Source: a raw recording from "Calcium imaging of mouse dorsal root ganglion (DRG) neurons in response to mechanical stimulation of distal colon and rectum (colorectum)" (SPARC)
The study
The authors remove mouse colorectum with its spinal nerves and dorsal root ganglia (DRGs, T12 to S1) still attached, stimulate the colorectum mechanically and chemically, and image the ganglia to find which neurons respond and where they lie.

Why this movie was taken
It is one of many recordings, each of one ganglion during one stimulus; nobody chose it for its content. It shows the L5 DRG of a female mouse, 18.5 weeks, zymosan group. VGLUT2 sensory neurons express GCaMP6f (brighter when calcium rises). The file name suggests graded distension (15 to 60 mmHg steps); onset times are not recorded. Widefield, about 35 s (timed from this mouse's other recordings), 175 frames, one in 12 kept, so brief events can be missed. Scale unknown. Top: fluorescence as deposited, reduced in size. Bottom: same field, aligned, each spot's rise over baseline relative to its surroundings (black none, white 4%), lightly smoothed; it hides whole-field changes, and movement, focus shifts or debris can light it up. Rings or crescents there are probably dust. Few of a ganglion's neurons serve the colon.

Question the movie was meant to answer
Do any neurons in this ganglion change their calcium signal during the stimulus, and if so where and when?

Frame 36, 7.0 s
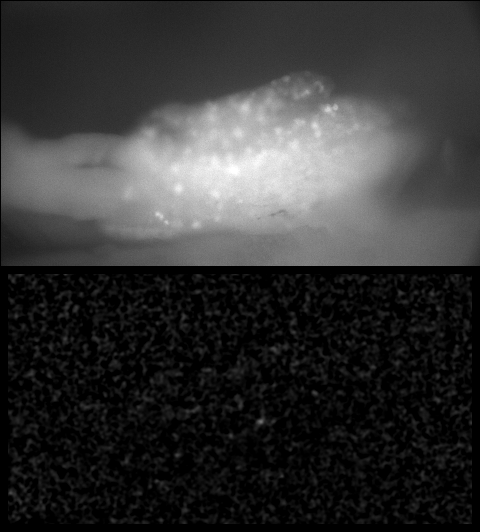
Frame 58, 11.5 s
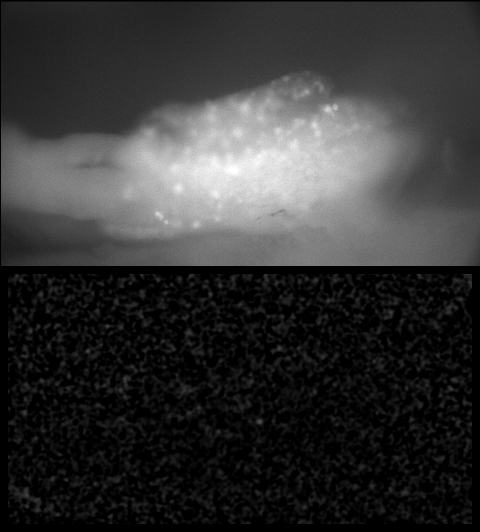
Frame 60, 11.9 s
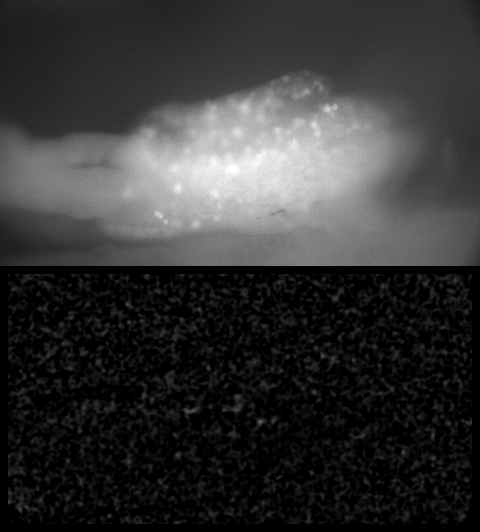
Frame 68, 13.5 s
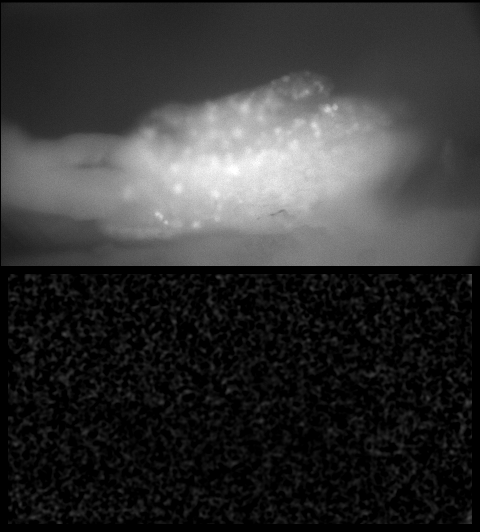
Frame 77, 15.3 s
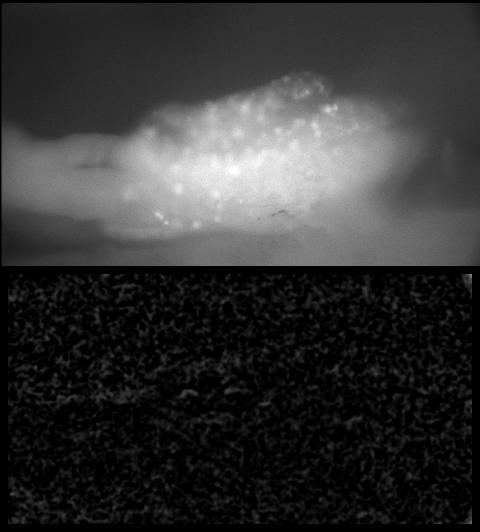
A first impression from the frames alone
The displacement looks rhythmic, with a period near 6.5 s, not irregular as the notes said. Seen: shifts one way come at about 7.0, 13.3, 19.9 and 26.4 s, and shifts back at about 11.7, 18.2, 24.7 and 31.3 s. Each series is spaced about 6.3 to 6.6 s, and each cycle has a long phase of about 4.7 to 4.9 s and a short one of about 1.6 to 1.7 s. My notes called this irregular because they mixed the two directions. The pattern is not seen before 7 s. After 31.3 s the next expected shift, near 33 s, gives only a dimming crescent. Slow drift added to a rhythm could explain both. Inference: possible sources are pulsed bath flow or dripping, a cycling pressure device, residual colonic contractions pulling the nerves, aliasing of faster vibration by keeping one frame in 12, or block-wise registration. If it is colonic or pressure-driven, it would be a mechanical time stamp that the recording otherwise lacks. The small neuron's two discharges fall at different phases, so nothing shows that the rhythm drives it.

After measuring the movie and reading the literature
Ganglion shifts four times, matching four bowel distensions
The "rhythm" in this movie is very probably the experiment itself: the ganglion is tugged aside four times for about 5 seconds each, as expected from four programmed inflations of the attached bowel, although no pressure log was available to prove it.

Two tests could not be run: matching the motion to a pressure or valve log, and repeating it at full frame rate. What follows on cause is inference.

Seen. The reader's timing is right. Reconstructed from the blank registration margin plus the residual shift, the ganglion is nearly still until about 7.0 s, then moves up and left in 4 plateaus starting near 7.0, 13.3, 19.8 and 26.3 s and ending near 11.7, 18.1, 24.7 and 31.3 s. Four pulses fit better than three, five, one long step or an ongoing square rhythm (x-axis R2 0.93 against 0.80, 0.75, 0.69 and 0.50), and better than any of 500 shuffles of the same steps. So it is a four-pulse train, not a continuing rhythm; the missing shift near 33 s means the train had ended.

Repeats. It occurs in 3 of 3 distension movies from this mouse (two L5, one L1) and in 0 of 2 shear movies of the same L5 ganglion, where one step fits better. The two L5 movies may be one trial on two cameras. The only other mouse tested, T13, does not clearly repeat it: a single step fits as well, and one x-axis gap is absent. The four-pulse template alone also scored above chance in one shear movie, so I rely on the gaps.

Could processing make it? Registration quantises the shifts and causes the flicker after 32 s. It is unlikely to create the train: onset differs between L5 files, L1 shows it without any margin, and dust rings change as crescents in step. Background patches tracked it only weakly. One frame in 12 limits edge timing to about 0.2 s.

Cause. The Methods give 15, 30, 45 and 60 mmHg in 5-s steps, by valves run from the imaging program. Four pulses of about 5 s, the first the smallest, fit. Equal pulses 2-4 (3.07, 2.99, 2.97 px) do not show grading and require the pull to saturate; the pressure of each pulse is unproven. I put distension at about 90%.

Known. PMC7991386 reports ganglion translation during distension and, by its caption, plots it in Fig. 3C, as an artefact. Only this file's pulse times are left as new.

With those times, no cell-like spot brightens clearly in step in this movie; two small spots dim. The test is limited, but fits the earlier report of 7 of 791 responsive neurons in L5.

The observation is confirmed and the cause ordinary. Of the reader's listed sources, the pressure device is favoured.

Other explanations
Other valve- or device-timed stimulus, or device transients rather than graded pressure (about 5%): equal pulses 2-4 leave room; needs the log.
Residual colonic contractions (about 2%): would not readily give four square, equally long pulses and then stop, in both L5 and L1; an earlier protocol of the group has nifedipine in the bath. Not excluded by direct test.
Pump, drip or bath flow (about 1%): should run before 7 s and after 31 s and in shear movies; an ongoing square rhythm fits worse (R2 0.50 against 0.93).
Aliasing by keeping 1 frame in 12 (under 1%): does not explain a still baseline and one-sided plateaus; not tested at full rate.
Block-wise registration (about 1%): trains start at frame 36 and at 29-30 in two L5 files; in L1 the train appears without any blank margin; crescents agree. Registration does quantise shifts into half-pixel steps and causes the late flicker.

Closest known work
Nearest: PMC7991386 (opened). Same: group, preparation, stimulus, distension-driven translation, frame-by-frame shift plot. Differs: treated as an artefact to remove; the text read does not use it as a stimulus clock. Left as new: only the pulse times of this file. PMC6513768 (opened, passages): same four 5-s steps; says imaging needs movement of no more than a few microns; 7 of 791 responsive neurons in L5, all high-threshold. Other hits not opened; none looked closer by title and abstract opening.

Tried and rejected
Camera-fixed background patches as an independent displacement measure: mostly same sign, but weak and inconsistent (main r 0.05 to 0.70), so not relied on.
T13 as a repeat: dropped after a check.
First neuron map spoiled by blank margins; redone with a tissue mask. Largest locked changes lie mostly on rings and come in bright/dim pairs; small spots at (154,273) and (189,177) dim by 1.0 and 0.8% with the pulses, unexplained. A 3% transient injected in the last three pulses came back as 0.86% against map SD 0.17% at one site, so a response of that size would probably be visible there; smaller, briefer, single-pulse or ring-masked responses might not.
The first stage's two neuron discharges were not re-examined. Microns not given: scale not recorded.

